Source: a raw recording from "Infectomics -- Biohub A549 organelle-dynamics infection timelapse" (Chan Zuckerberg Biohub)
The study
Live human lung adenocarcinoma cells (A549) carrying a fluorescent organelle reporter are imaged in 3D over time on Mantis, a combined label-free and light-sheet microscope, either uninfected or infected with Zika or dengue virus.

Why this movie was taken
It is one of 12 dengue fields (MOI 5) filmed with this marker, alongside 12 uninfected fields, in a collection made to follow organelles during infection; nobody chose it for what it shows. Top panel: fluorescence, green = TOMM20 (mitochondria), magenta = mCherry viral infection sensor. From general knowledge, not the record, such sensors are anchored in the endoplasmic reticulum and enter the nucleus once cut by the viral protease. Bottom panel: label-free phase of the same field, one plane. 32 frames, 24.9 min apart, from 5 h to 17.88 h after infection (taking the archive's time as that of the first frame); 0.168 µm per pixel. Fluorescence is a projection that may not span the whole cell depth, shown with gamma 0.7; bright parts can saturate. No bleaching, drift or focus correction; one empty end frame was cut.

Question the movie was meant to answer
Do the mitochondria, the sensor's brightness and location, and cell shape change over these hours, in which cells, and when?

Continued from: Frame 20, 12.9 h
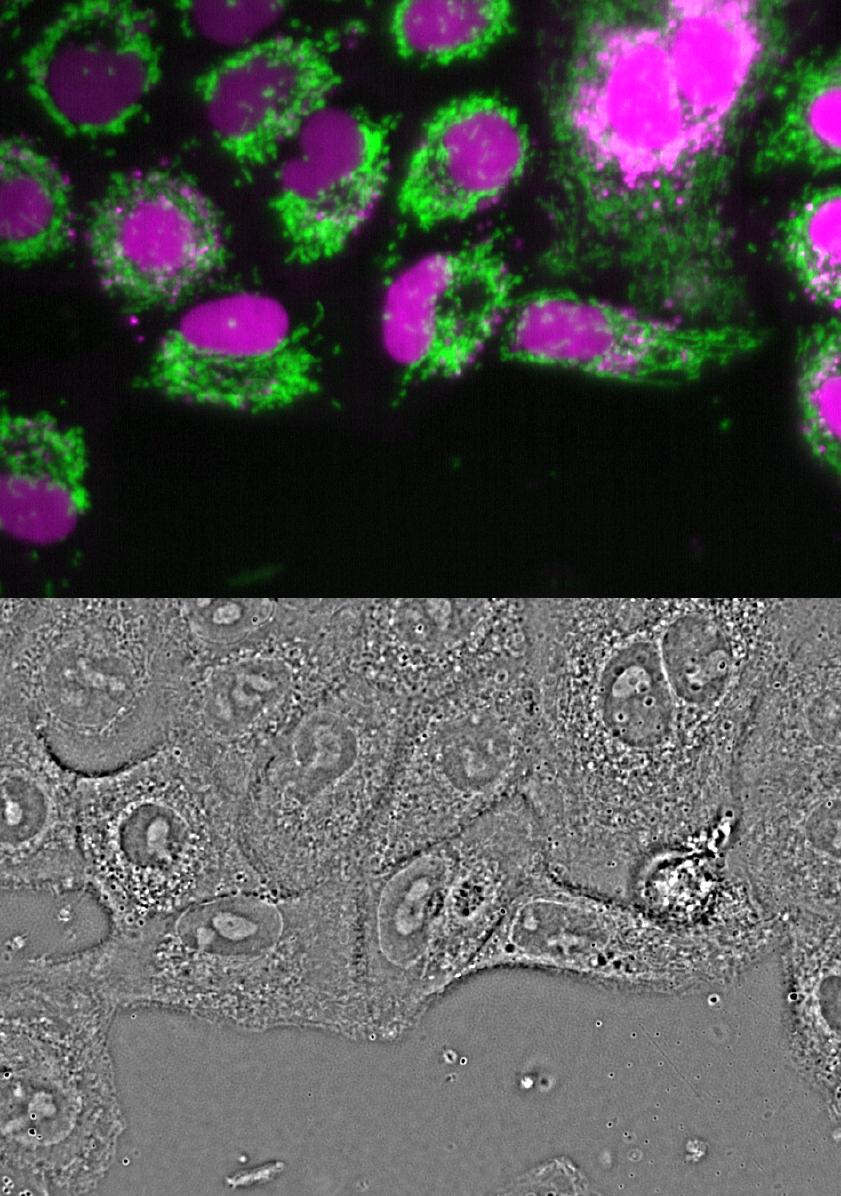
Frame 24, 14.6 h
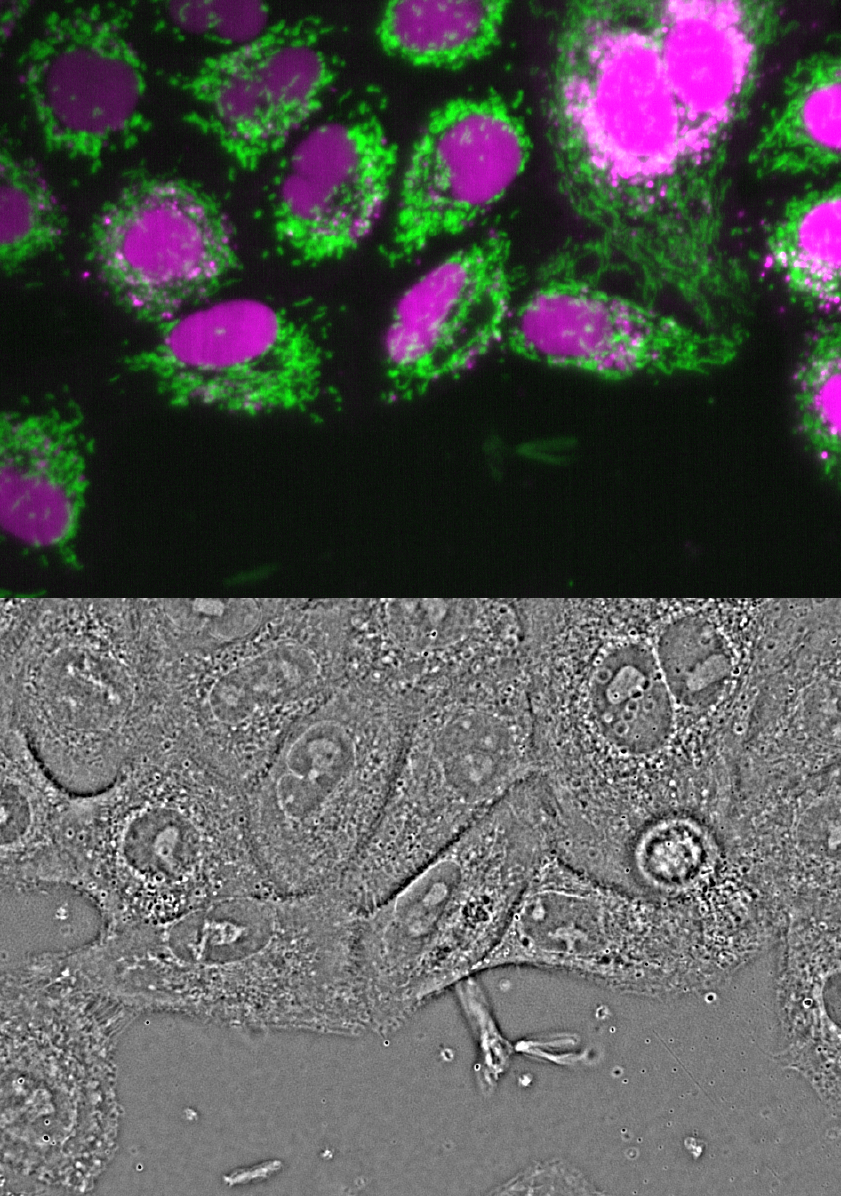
The remains of the dead cell round up into one smooth sphere. The ragged cluster at 12.9 h loses its trailing fragments by 13.3 h and has a sharp circular border from 13.7 h onward. Neighbouring epithelial cells may have enclosed it in a phagosome, since airway epithelial cells can ingest apoptotic cells [PMC7448217], but swelling in secondary necrosis would look similar and no engulfing membrane is resolved.

The middle edge cell narrows and lengthens. Its curved nucleus straightens into an oval, and the gap in its TOMM20-marked network closes to a slit while the granule cluster remains. The compartment therefore deforms easily, favouring loosely clustered granules over a rigid body. The branched object beside this cell at 14.6 h drifted in and is not a protrusion.

The granular cell's perinuclear ring loosens and its nucleus begins to enlarge again, arguing against progressive stress. The binucleate cell's mitochondria resolve as long threads, so its network remains filamentous.

Sensor in the late-filling nuclei gains only a little more, so accumulation is slowing. Many nuclei brighten together at 13.7 h, when detail is soft, so the middle edge cell's flash there is probably focus. Both nuclei of the first division's daughters now look lobed; mechanical squeezing or an uneven nuclear rebuild could do this.

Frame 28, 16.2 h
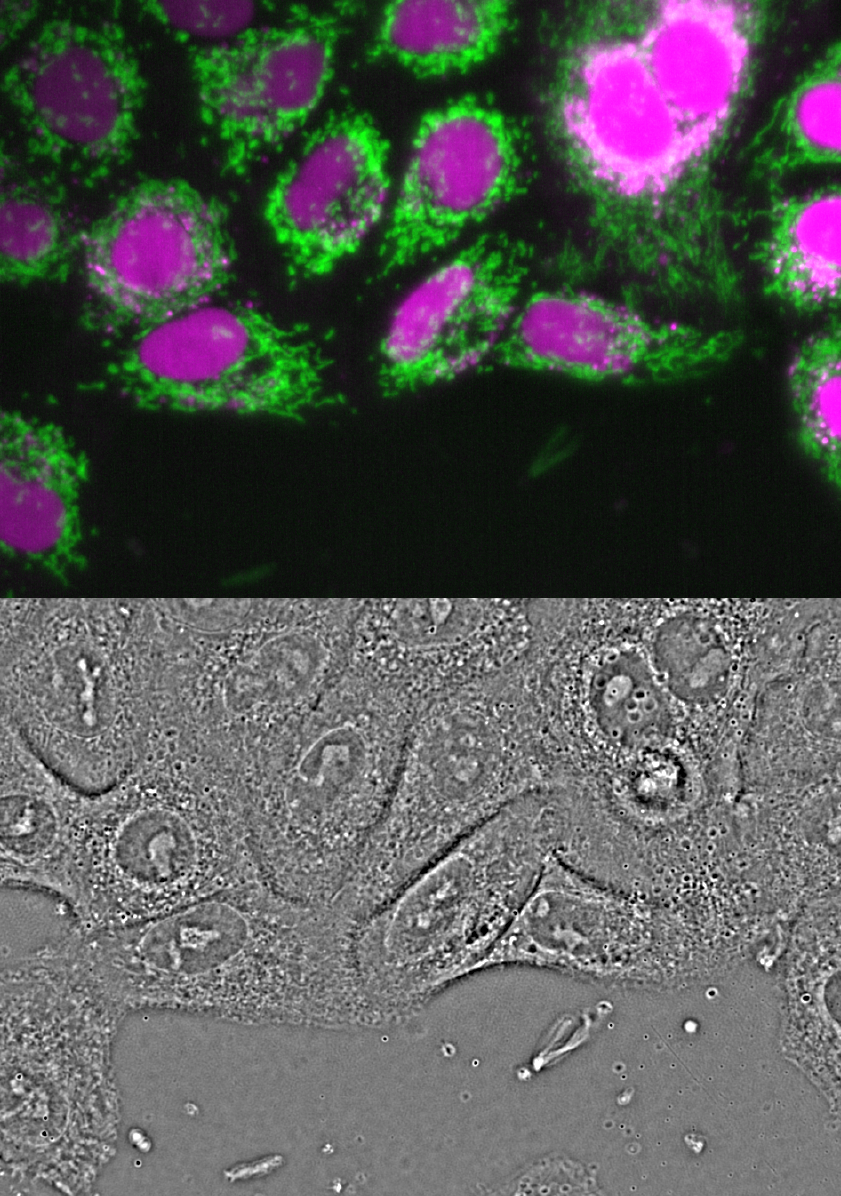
The binucleate cell now appears to be handling the dead cell's remains. The sphere travels inward from that cell's periphery in steady steps, about 12 µm in 1.7 h, and by 16.2 h sits against its lower nucleus. This fits the phagocytosis reading: dynein typically carries maturing phagosomes along microtubules toward perinuclear lysosomes. A corpse stuck to the upper surface and drawn inward by actin flow would look similar. The TOMM20-marked network runs on beneath the sphere without a hole, so the sphere lies above the projected mitochondria, and no enclosing membrane is resolved; inward transport is firm, enclosure is not.

In the middle edge cell, mitochondrial strands cross the former gap by 15.8 h and the granule cluster becomes smaller and patchier in phase. Some granules remain at 16.2 h and they slip in and out of the phase plane, so dispersal is unproven. The edge cell to its left extends more of its TOMM20-marked mitochondria along the sheet border, leaving a more open network beside the nucleus; redistribution explains this without fragmentation.

Nuclear sensor has levelled off: the late-filling nuclei hold their gains, and the binucleate cell's nuclei stay saturated with a bright rim of crowded puncta and glare around them. The granular cell remains spread.

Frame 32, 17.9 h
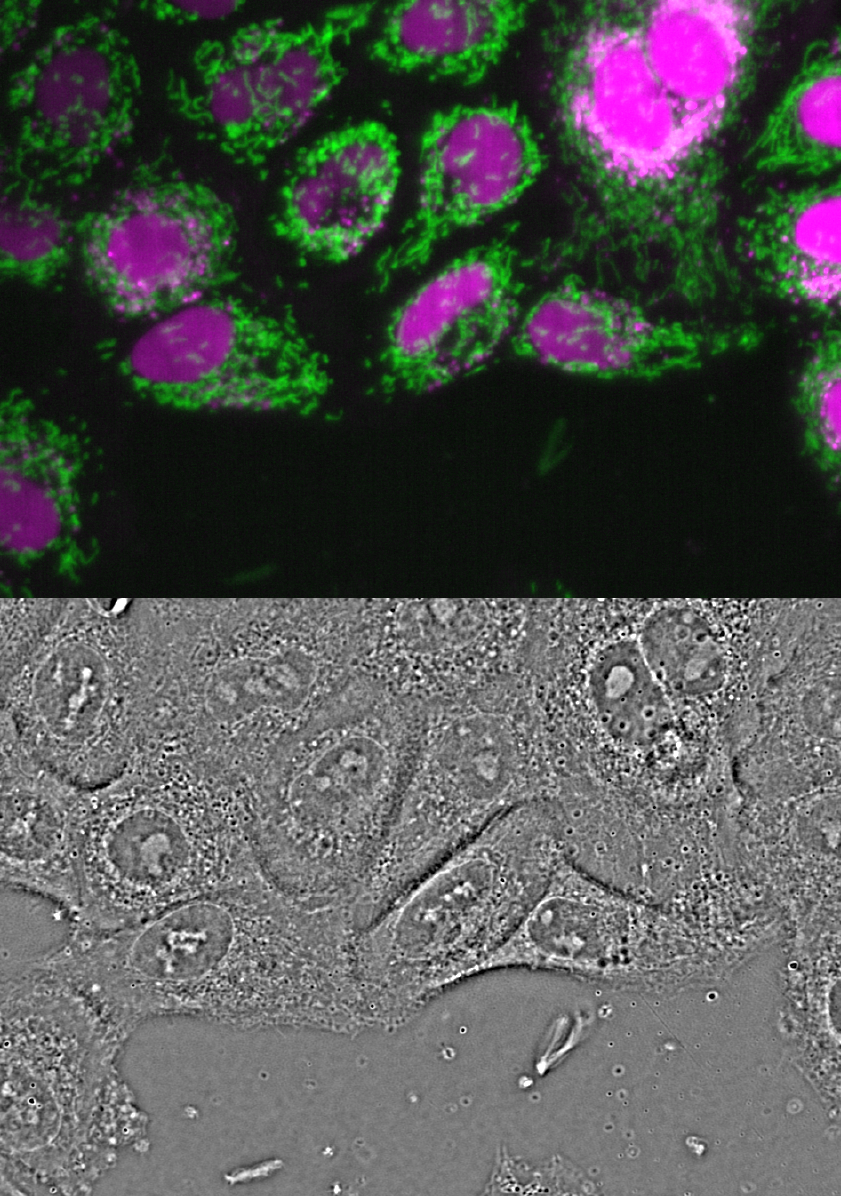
The dead cell's remains appear to be breaking down beside the binucleate cell's lower nucleus. The body stays round through 17.0 h, loses its crisp edge at 17.5 h, and by 17.9 h is a flatter, irregular patch of granules. Lysosomal digestion of a phagosome would do this after inward transport, and it fits engulfment better than swelling; a shift in the phase plane could exaggerate it.

From 16.6 h, thin mitochondrial threads appear across the nuclei of several cells. Because they appear so widely together, the projection has probably reached mitochondria lying above or below the nucleus, rather than the networks fusing. The cell above the middle edge cell draws mitochondria into a strand-like tail. In the middle edge cell the mesh still has holes, so its granule compartment has not fully dispersed.

Most unsaturated nuclei dim in the last three frames. The same change of depth would cause this, so it does not show that sensor leaves the nucleus. Even so, the late-filling nuclei stay well above their early levels and the binucleate cell's remain near saturation. The movie ends with cells spread, mitochondria filamentous or short much as before, and sensor concentrated in almost every nucleus, as expected if viral protease is active across this sheet while mitochondria and cell shape are still largely intact.

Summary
These A549 cells fill their nuclei with the viral sensor while keeping a loose epithelial sheet in which they divide, repolarise and move organelles. Several nuclei are already bright at 5.0 h. The binucleate cell's two nuclei then rise to saturation by 8.3 h, and initially poor nuclei fill more slowly between 9.6 and 14 h before levelling off. The cell cycle continues under dengue exposure: one cell divides by 6.2–6.7 h, another at the field's top edge by 6.7 h, and a third by 8.3 h. In the last two, nuclear sensor disperses around envelope breakdown (5.8 and 7.9 h) and returns in the daughters (6.7 and 8.7 h). One edge cell dies, apparently by apoptosis, at 5.8 h. Its fragments cluster, become a sphere by 13.7 h, move to the binucleate cell's lower nucleus by 16.2 h and lose their form by 17.9 h, as expected if that cell engulfs and digests them. Edge cells repolarise, carrying mitochondria with them, and the middle one gathers granules into a compartment from about 11.6 h.

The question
The sensor changes clearly. In uninfected fields nuclei typically hold about half to three-quarters of the sensor around them and do not fill; here the typical nucleus holds about twice its surroundings at 5 h and about seven times by 16.6 h, partly because cytoplasmic haze fades. Viral cleavage is the best explanation, and a similar reporter rose only in infected cells, from about 8 h [PMC9640912]. Filling by 5 h is therefore early and leaves some doubt about the clock or leaky cleavage. The binucleate cell and a neighbour at the field's edge fill first (5.0–8.3 h); the first division's daughters and a cell higher in the sheet fill late. Saturation hides further gain, and dimming after 16.6 h is probably a change of depth. Mitochondria change position and mesh shape, most clearly in edge and dividing cells, but show no lasting fragmentation or collapse (5.0, 14.6, 17.9 h); crowding beside the binucleate cell's nuclei could hide subtle shortening. Cell shape changes through division, death and repolarisation, and none of these can be assigned to infection. One granular cell's nucleus shrinks by about a quarter in area by 12.9 h and recovers.

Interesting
1. Nuclei fill on different schedules within one sheet: the binucleate cell saturates by 8.3 h, while the late cells gain two- to threefold from 9.6 to 14 h. I am confident of the rise, less so of why timing differs: infection time, viral dose or sensor level could each set it. Viral RNA or NS3 staining of the same cells, with a protease-resistant sensor, would separate them.

2. The binucleate cell probably clears its dead neighbour (13.7–17.9 h), which could deliver viral material if the corpse was infected; the corpse's nuclear sensor at 5 h suggests it was. I am fairly confident of the inward transport, less so of engulfment, because the mitochondrial network shows no hole beneath the sphere. Membrane and LAMP1 labels in 3D would show enclosure and lysosome fusion, and viral RNA staining would test transfer.

3. The middle edge cell forms a granule compartment that excludes mitochondria and is ringed by sensor puncta, in the hollow of its curved nucleus at 12.9 h. It could be lysosomes or lipid droplets gathered at the centrosome. The gap is clear and its content unknown. LysoTracker, BODIPY and centrosome labels would identify it, and dynein inhibition would test transport.

4. Mitosis redistributes the sensor: daughters of sensor-bright mothers rebuild bright nuclei within about an hour, whereas daughters of a sensor-poor mother, like uninfected daughters, start dark. Nuclear signal after division therefore partly reports cleavage that happened before it. A nuclear-envelope marker would time the loss and return.

